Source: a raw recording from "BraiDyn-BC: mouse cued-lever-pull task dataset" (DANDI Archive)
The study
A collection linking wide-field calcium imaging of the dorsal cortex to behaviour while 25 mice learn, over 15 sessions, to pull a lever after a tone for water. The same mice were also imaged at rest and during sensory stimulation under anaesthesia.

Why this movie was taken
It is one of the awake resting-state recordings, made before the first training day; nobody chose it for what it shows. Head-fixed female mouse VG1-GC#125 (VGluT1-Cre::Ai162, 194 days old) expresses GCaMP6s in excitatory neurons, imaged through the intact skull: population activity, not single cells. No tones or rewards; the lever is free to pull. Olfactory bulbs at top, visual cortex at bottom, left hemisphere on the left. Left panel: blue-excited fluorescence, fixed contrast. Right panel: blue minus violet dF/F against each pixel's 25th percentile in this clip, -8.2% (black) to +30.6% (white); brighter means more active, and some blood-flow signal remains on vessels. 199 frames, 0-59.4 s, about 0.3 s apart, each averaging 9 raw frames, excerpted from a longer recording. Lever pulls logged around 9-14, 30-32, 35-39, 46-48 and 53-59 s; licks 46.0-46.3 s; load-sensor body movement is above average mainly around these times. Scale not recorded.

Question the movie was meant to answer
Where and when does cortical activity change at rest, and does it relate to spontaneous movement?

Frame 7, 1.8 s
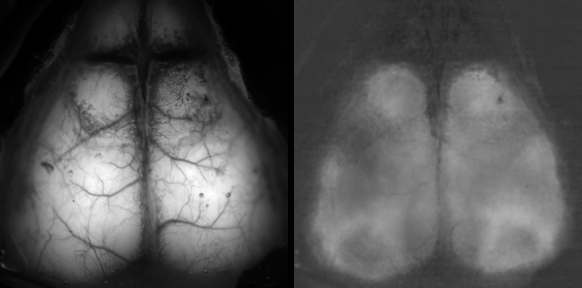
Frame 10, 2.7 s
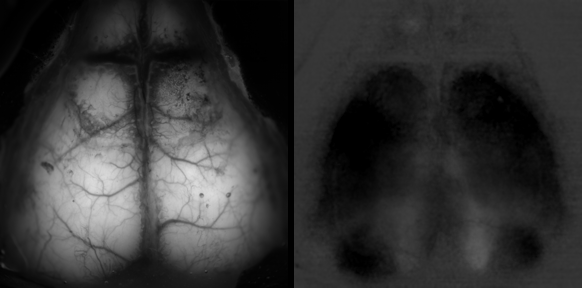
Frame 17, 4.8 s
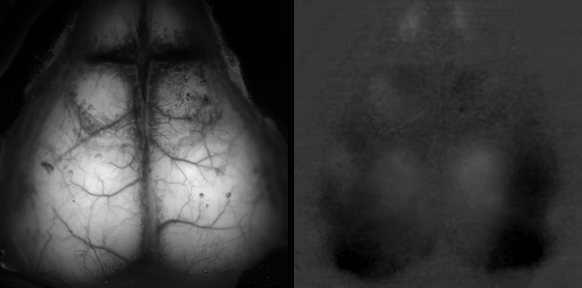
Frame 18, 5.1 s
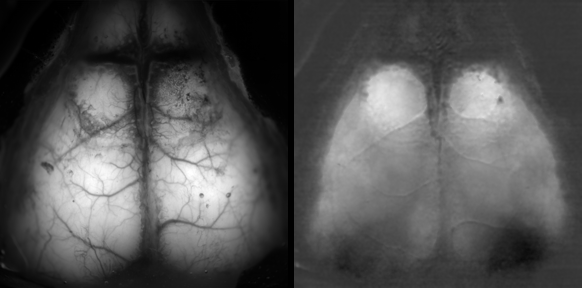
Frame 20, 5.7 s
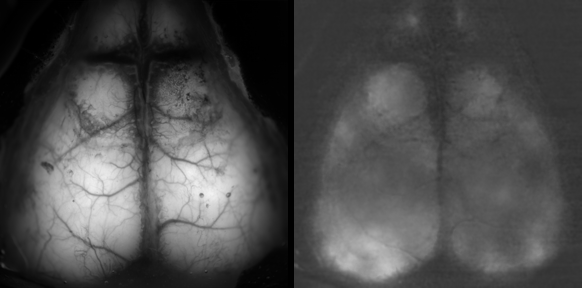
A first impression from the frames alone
Three pull-free, cortex-wide calcium bursts that switch on and off within 1-3 frames and end in deep bilateral troughs. Seen: excitatory neurons across the dorsal cortex brighten together at 1.8, 5.1-5.4 and 18.0-18.3 s, then fall below their usual low level by 2.7, 6.0-6.6 and 18.9 s. No pull is logged and load-sensor movement is low. Per the notes, uncorrected fluorescence shows the rises and troughs about equally, so blood-flow subtraction does not create them. Established: GCaMP6s decay is usually slow, so this steepness suggests firing stops abruptly; some GCaMP6 transgenic lines show brief, large, epileptiform frontal-lateral events. Inference: these are arousal bursts followed by a shared pause, or interictal-like events. The strong spread into visual cortex and the changing layout are atypical of the known epileptiform form, but fluorescence alone cannot decide.

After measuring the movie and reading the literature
Brief brain-wide activity bursts, often with small movements
Three times in one minute, activity in a mouse that appeared to be still flashed across much of the cortex for under a second and then dipped; the brain image shifted slightly around all three flashes, which suggests but does not prove ordinary movement- or arousal-linked activity.

What could not be tested comes first: no face or pupil video, 30 Hz data or field potential was available, so the cause of these bursts is open.

The bursts are real, 3 of 3. In the resting mouse mean cortical signal rises 12-18% within one or two frames near 1.8, 5.1 and 18.0 s, is near baseline two or three frames after the peak, and then falls to 4-6% below the reference level. These troughs are among the lowest 2% of frames, also in blue fluorescence alone. Violet is almost flat during the rises; blood flow deepens the raw troughs but cannot account for them. Nine-frame averaging can only blur such events, and the percentile baseline alone would not place the troughs there.

Two parts of the first description need correcting. The cortex does not always switch together: in the second burst left visual cortex peaks at 6.0 s, when frontal cortex is already in its trough, and the first two maps are anticorrelated. And the mouse was not motionless: the image, including bone and bulb, shifts 0.11-0.24 pixel around all three bursts, a shift that brightness changes do not fake.

The link to movement is partial. Across 23 brief bursts in six clips displacement exceeds chance, but only 13 of 23 pass the 80th percentile and 5 fall below the median, including the third main burst and two large day-11 bursts. Only 19 of 86 displacement onsets fall near a brief burst. Nor does displacement demonstrably lead: it follows the third peak.

Brief bursts occur in 5 of 5 other clips. Deep troughs follow 3 of 3, 4 of 7 and 1 of 3 bursts in this mouse, but 0 of 10 in three others. Burst-plus-deep-trough is therefore counted in one mouse only.

The commitment is to movement- or arousal-linked activation followed by reduced firing, about 60%, an inference. Interictal-like events keep about 23%. PMC5604087, the nearest paper opened, describes large, brief, bilateral events in related lines that are stereotyped and usually weak in visual cortex; here layouts vary and can favour visual cortex, but day-11 widths are nearly constant. Slow-wave-like alternation at rest keeps about 16%. What remains new is a description in one mouse. The archive's videos and raw data could test order and clustering; a field-potential recording would decide the epileptiform question. The source passages read do not report these events.

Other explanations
1. Interictal-like discharge, about 23%.
FOR: >10% dF/F, brief, bilateral, 3 per minute in the main clip and 7 on day 11; frontal prominence up to 37%; 6 of 7 day-11 bursts have widths 0.55-0.80 s; deep troughs cluster in this mouse; two large bursts without displacement fit the known lack of obvious behaviour; the Methods passages returned mention no doxycycline.
AGAINST: layouts vary, event 1 is strongest in visual cortex, amplitude is graded, and smaller brief peaks occur in 3 of 3 other mice. Known events are stereotyped and usually weak in visual cortex.

2. Quiet-wake slow-wave-like burst and silence, movement incidental, about 16%.
FOR: troughs, frontal-to-visual sequence in event 2, bursts without displacement; published resting frontal fluctuations not tied to movement.
AGAINST: pooled displacement association; no state measure.

3. Artefact of motion, blood flow, averaging or display, about 1%.
AGAINST: shift at most 0.25 px versus 10-25% change over smooth cortex; violet flat at rises; troughs present in blue alone. Averaging 9 raw frames can only blur and lower a sub-second burst, and hides true width and order. The 25th-percentile baseline makes some values negative by construction, but these troughs are in the lowest 2% of frames and below the pre-burst level. A chosen 1-min excerpt can bias rates. Violet lags blue by 0.6-1.2 s (r=-0.67 at 0.9 s) and contributes to the raw trough; small embossed vessel edges are motion residue.

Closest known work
Nearest: PMC5604087 (opened). Same: >10% dF/F, brief, bilateral, often antero-lateral. Differs: stereotyped, separate prominence-width cluster, usually weak in visual cortex, confirmed with field potentials, mostly Ai93; Slc17a7-Cre;Camk2a-tTA;Ai93 1/5, Slc17a7-Cre;Ai95 0/7; Ai162 not in its incidence table.
PMC10592480 (opened by passages): awake cortex-wide activity, movement and arousal. Same: strong bilateral anterior-lateral fluctuations at rest, only partly tied to small movements. Differs: correlation states over 10 s, Thy1-jRGECO1a; the passages show no single bursts with troughs.
PMC9722264 (opened by passages): slow-wave bursts and silent periods with anterior-posterior spread, mainly anaesthetised; no epileptiform activity in four Emx1-Cre x Ai162 mice.
PMC12307678 (opened by passages): source data; cites Musall 2019 and Stringer 2019, not opened.
PMC11603655 and PMC11136495: search results only, not opened.
Left as new: only the description of three such bursts with troughs in this mouse, not a new kind of event.

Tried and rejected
Blood-flow origin of troughs: needs violet x2.7-3.8, rejected as main cause. Motion making the signal, and brightness making the apparent motion: injection test, rejected; an earlier injection was invalid because zeros entered at the edge. Movement as a necessary companion: rejected, 5 of 23 bursts have below-median displacement; movement as sufficient: rejected, 67 of 86 displacement onsets have no brief burst within 0.9 s. Separate cluster: not seen, but too coarse and short to exclude. Abnormally fast decay: undecidable without the floor. Not runnable: raw rate, pupil, face, field potential.

